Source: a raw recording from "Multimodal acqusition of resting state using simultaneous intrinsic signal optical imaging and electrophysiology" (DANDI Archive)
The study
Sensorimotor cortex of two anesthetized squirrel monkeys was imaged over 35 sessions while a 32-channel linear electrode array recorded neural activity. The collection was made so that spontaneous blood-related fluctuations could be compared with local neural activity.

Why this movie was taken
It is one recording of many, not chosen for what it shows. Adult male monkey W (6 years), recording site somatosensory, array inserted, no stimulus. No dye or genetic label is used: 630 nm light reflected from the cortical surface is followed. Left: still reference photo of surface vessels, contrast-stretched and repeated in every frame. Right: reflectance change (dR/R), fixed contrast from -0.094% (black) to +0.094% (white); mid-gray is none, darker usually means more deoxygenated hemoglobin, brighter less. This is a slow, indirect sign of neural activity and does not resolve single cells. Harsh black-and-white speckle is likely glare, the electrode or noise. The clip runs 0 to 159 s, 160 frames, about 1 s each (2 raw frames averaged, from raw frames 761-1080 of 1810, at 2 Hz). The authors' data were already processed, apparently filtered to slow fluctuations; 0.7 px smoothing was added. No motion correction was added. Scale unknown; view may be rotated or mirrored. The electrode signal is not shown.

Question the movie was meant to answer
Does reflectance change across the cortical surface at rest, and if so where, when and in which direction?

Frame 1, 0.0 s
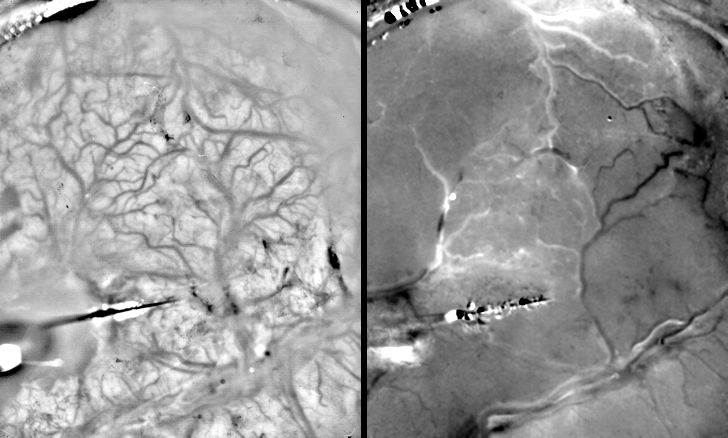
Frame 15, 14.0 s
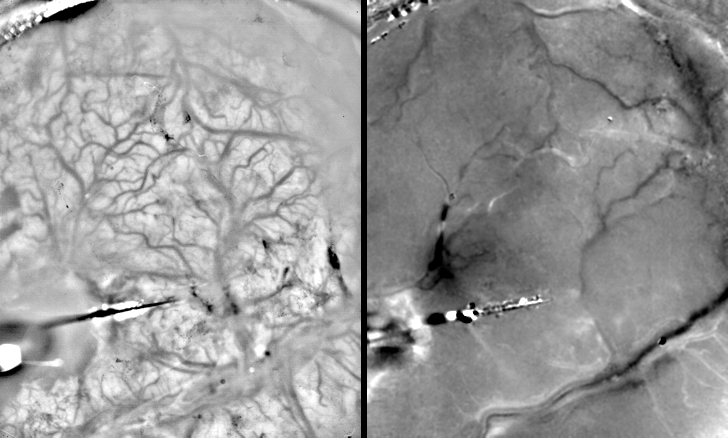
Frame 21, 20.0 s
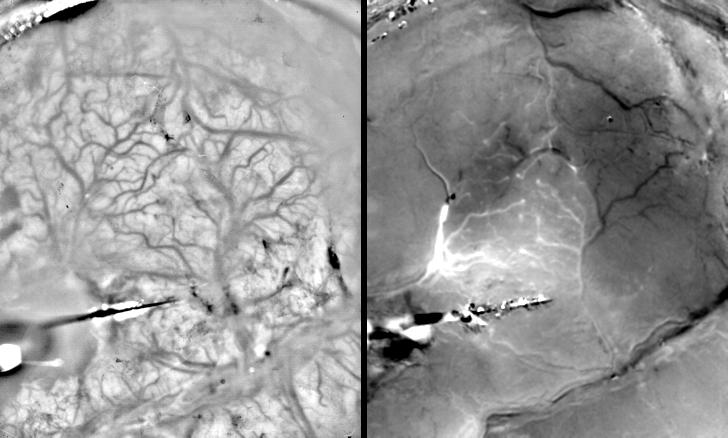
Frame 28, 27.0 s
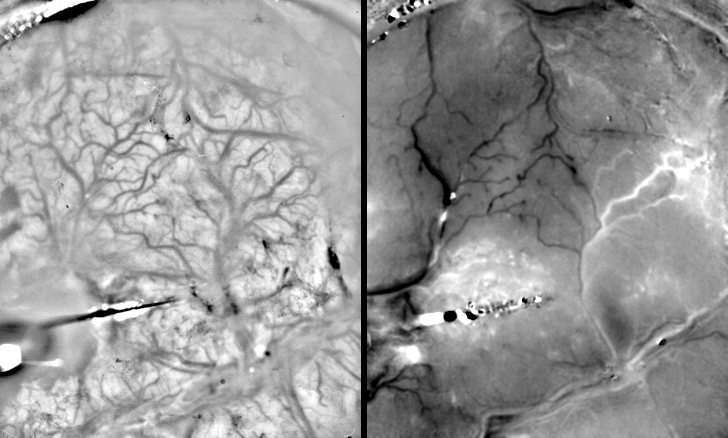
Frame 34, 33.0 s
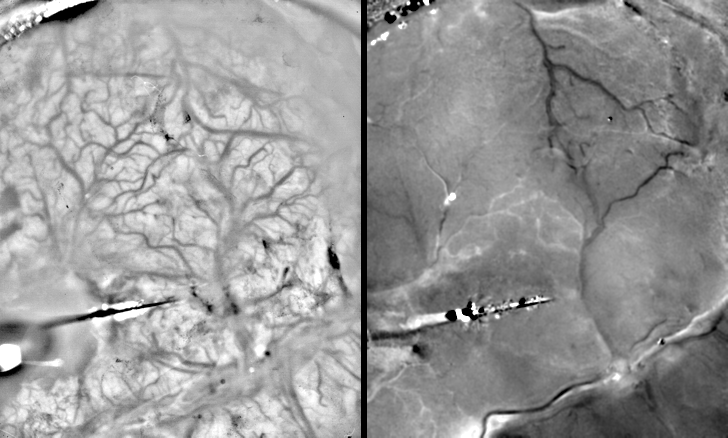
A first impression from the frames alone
The arched vessel behaves like an artery that widens with patch flushes and narrows with dips. Seen: the arch is dark while patch veins are bright (0, 20-22, 72, 143-145 s) and bright while they are dark (38-40, 136-138, 154-158 s). At 145-149 s a dark branch runs from the straight vessel toward it. The short patch segment often matches it (bright 13-14 and 38-40 s, dark 143-145 s) but is dark at 117-118 s while the arch is not. Inferred: spontaneous arterial diameter changes may be visible label-free and may drive the venous swings; the mismatch could mean distal segments are controlled separately.

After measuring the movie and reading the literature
One branching vessel runs opposite to patch veins
In one recording of a resting anesthetized monkey's cortex, a branching surface vessel darkens relative to its surroundings while nearby veins brighten, and the reverse; it may be an artery filling and emptying, but its width and type could not be tested and three other recordings did not show the pattern.

The tests that would show a widening artery (width, a second wavelength, flow direction, unfiltered data) cannot be run here, and the repeat test came out against the pattern in 0 of 3 other recordings of the same vessel. Those recordings are much quieter, so this is weak evidence either way.

What is seen: when flow to a cortical patch rises, its veins carry less deoxygenated blood and brighten at 630 nm. The arched vessel, measured against nearby tissue, does the opposite (r=-0.76 with vein A, -0.63 with patch tissue). This holds in both halves of the clip, weakens without the three largest flushes (-0.57 and -0.35), and is shared by two adjoining limbs.

'Dark while the veins are bright' is only partly right. Raw arch brightness barely relates to the veins (r=-0.13). It is darker than tissue on both sides at 3 of the reader's 4 flush times, and truly bright at 1 of 3 dips; at the others it is merely less bright or less dark than its surroundings. The arch follows its background weakly (0.66, against 1.79 for a vein), which alone inverts a background-subtracted signal. Adjacent tissue, mainly that above the arch, predicts 80% of its raw signal, leaving r=-0.31 with the veins. A vein draining that upper territory is therefore a serious rival. It fits 0, 13 and 145 s poorly.

An artery changing in blood volume is my leading inference, about 50%. The trough is no wider than the vessel in the photo, so dilation is not shown. The 2 s lag is not established, and causation of the venous swings is untested. A dark line joins the arch to a straight large vessel at 144-149 s, clearly in one of three flushes. The short segment departs from the arch near 56 and 118 s and may be another vessel, so separate distal control is not supported.

Motion is too small. Could processing do it? The clip is 320 of 1810 raw frames, averaged in pairs and lightly smoothed; 97% of arch power lies at 0.01-0.1 Hz, which makes chance correlations easier, but the surrogates keep that spectrum. Clipping affects 1.3% of samples. The near-zero field median suggests removal of a global signal: uniform subtraction cannot create local contrast, but it can alter raw signs, and pixelwise regression could do more. The excerpt may overrepresent large flushes.

No analysis exists in the record. Spontaneous arteriole diameter changes (PMC7758068) and upstream dilation (PMC7481125) are known in mice.

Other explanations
(a) Weak following of tissue, inverted by background subtraction. For: a=0.66; 38-40, 72 and 154-158 s; partial r -0.31; in 16217865 contrast vs its own background r=-0.54. Against: excursions beyond both flanks listed above. Sole cause 0.15; contributor very likely.
(b) Oxygenation, for example a vein draining the territory above the arch. For: weight +1.23 on tissue above; at 20-22, 136 and 143 s the core is roughly what a vein-like gain (1.79) on that tissue would give; unchanged trough width. Against: at 0 s the core is -16 while both flanks are +15 and +18; at 13 s +30 with flanks near zero; at 145 s -50 with flanks -16 and +10. 0.3.
(c) Motion: local shift explains a median of about 2% (max 11%) of variance; injected shifts are recovered (R2 0.23, 0.73, 0.96 at 0.001, 0.003, 0.01 px); predicted arch SD 0.35-0.49 vs 18.5. But fitted shift correlates with the arch (r 0.59-0.66), and free-scale removal leaves r -0.31 to -0.58 with vein A. 0.03.
(d) Focus: should move arch and veins the same way (inference). 0.01.
(e) Processing, see full report. 0.03 as main cause.

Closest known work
Nearest: PMC7481125 (opened, passages): awake mouse, stimulus-evoked dilation spreading from arteriole to upstream pial artery, by intrinsic imaging and label-free OCT. Same: arteries followed without label. Differs: species, stimulus, measured diameter.
PMC12285523 (opened, passages): anesthetized mouse, spontaneous 0.06-0.2 Hz hemoglobin oscillations with artery, vein and parenchyma regions, tied to neural activity. Differs: multispectral, mouse.
PMC6099526 (opened, passages): human cortex, slow oxy/deoxy oscillations; Figure 4 caption says arteries do or just do not take part.
PMC7758068 (opened, passages): spontaneous arteriole diameter changes in mice during rest and sleep.
PMC9048976 (opened, passages): cat arteries dilate to stimuli; cites earlier work that veins do not.
PMC7657412 (opened, passages): human vessels separated from tissue by low-frequency hemodynamics.
Left as new, if the artery reading holds: only that a single 630 nm channel in resting squirrel monkey may show it by sign.

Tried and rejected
Rigid shift with positive control: too small. Weak following alone: insufficient. Two-second lag: not resolved. Width from mode shape: inconclusive. Short segment as the arch's distal limb: doubtful. Replication: 0 of 3. SIFT unavailable, replaced by template matching.

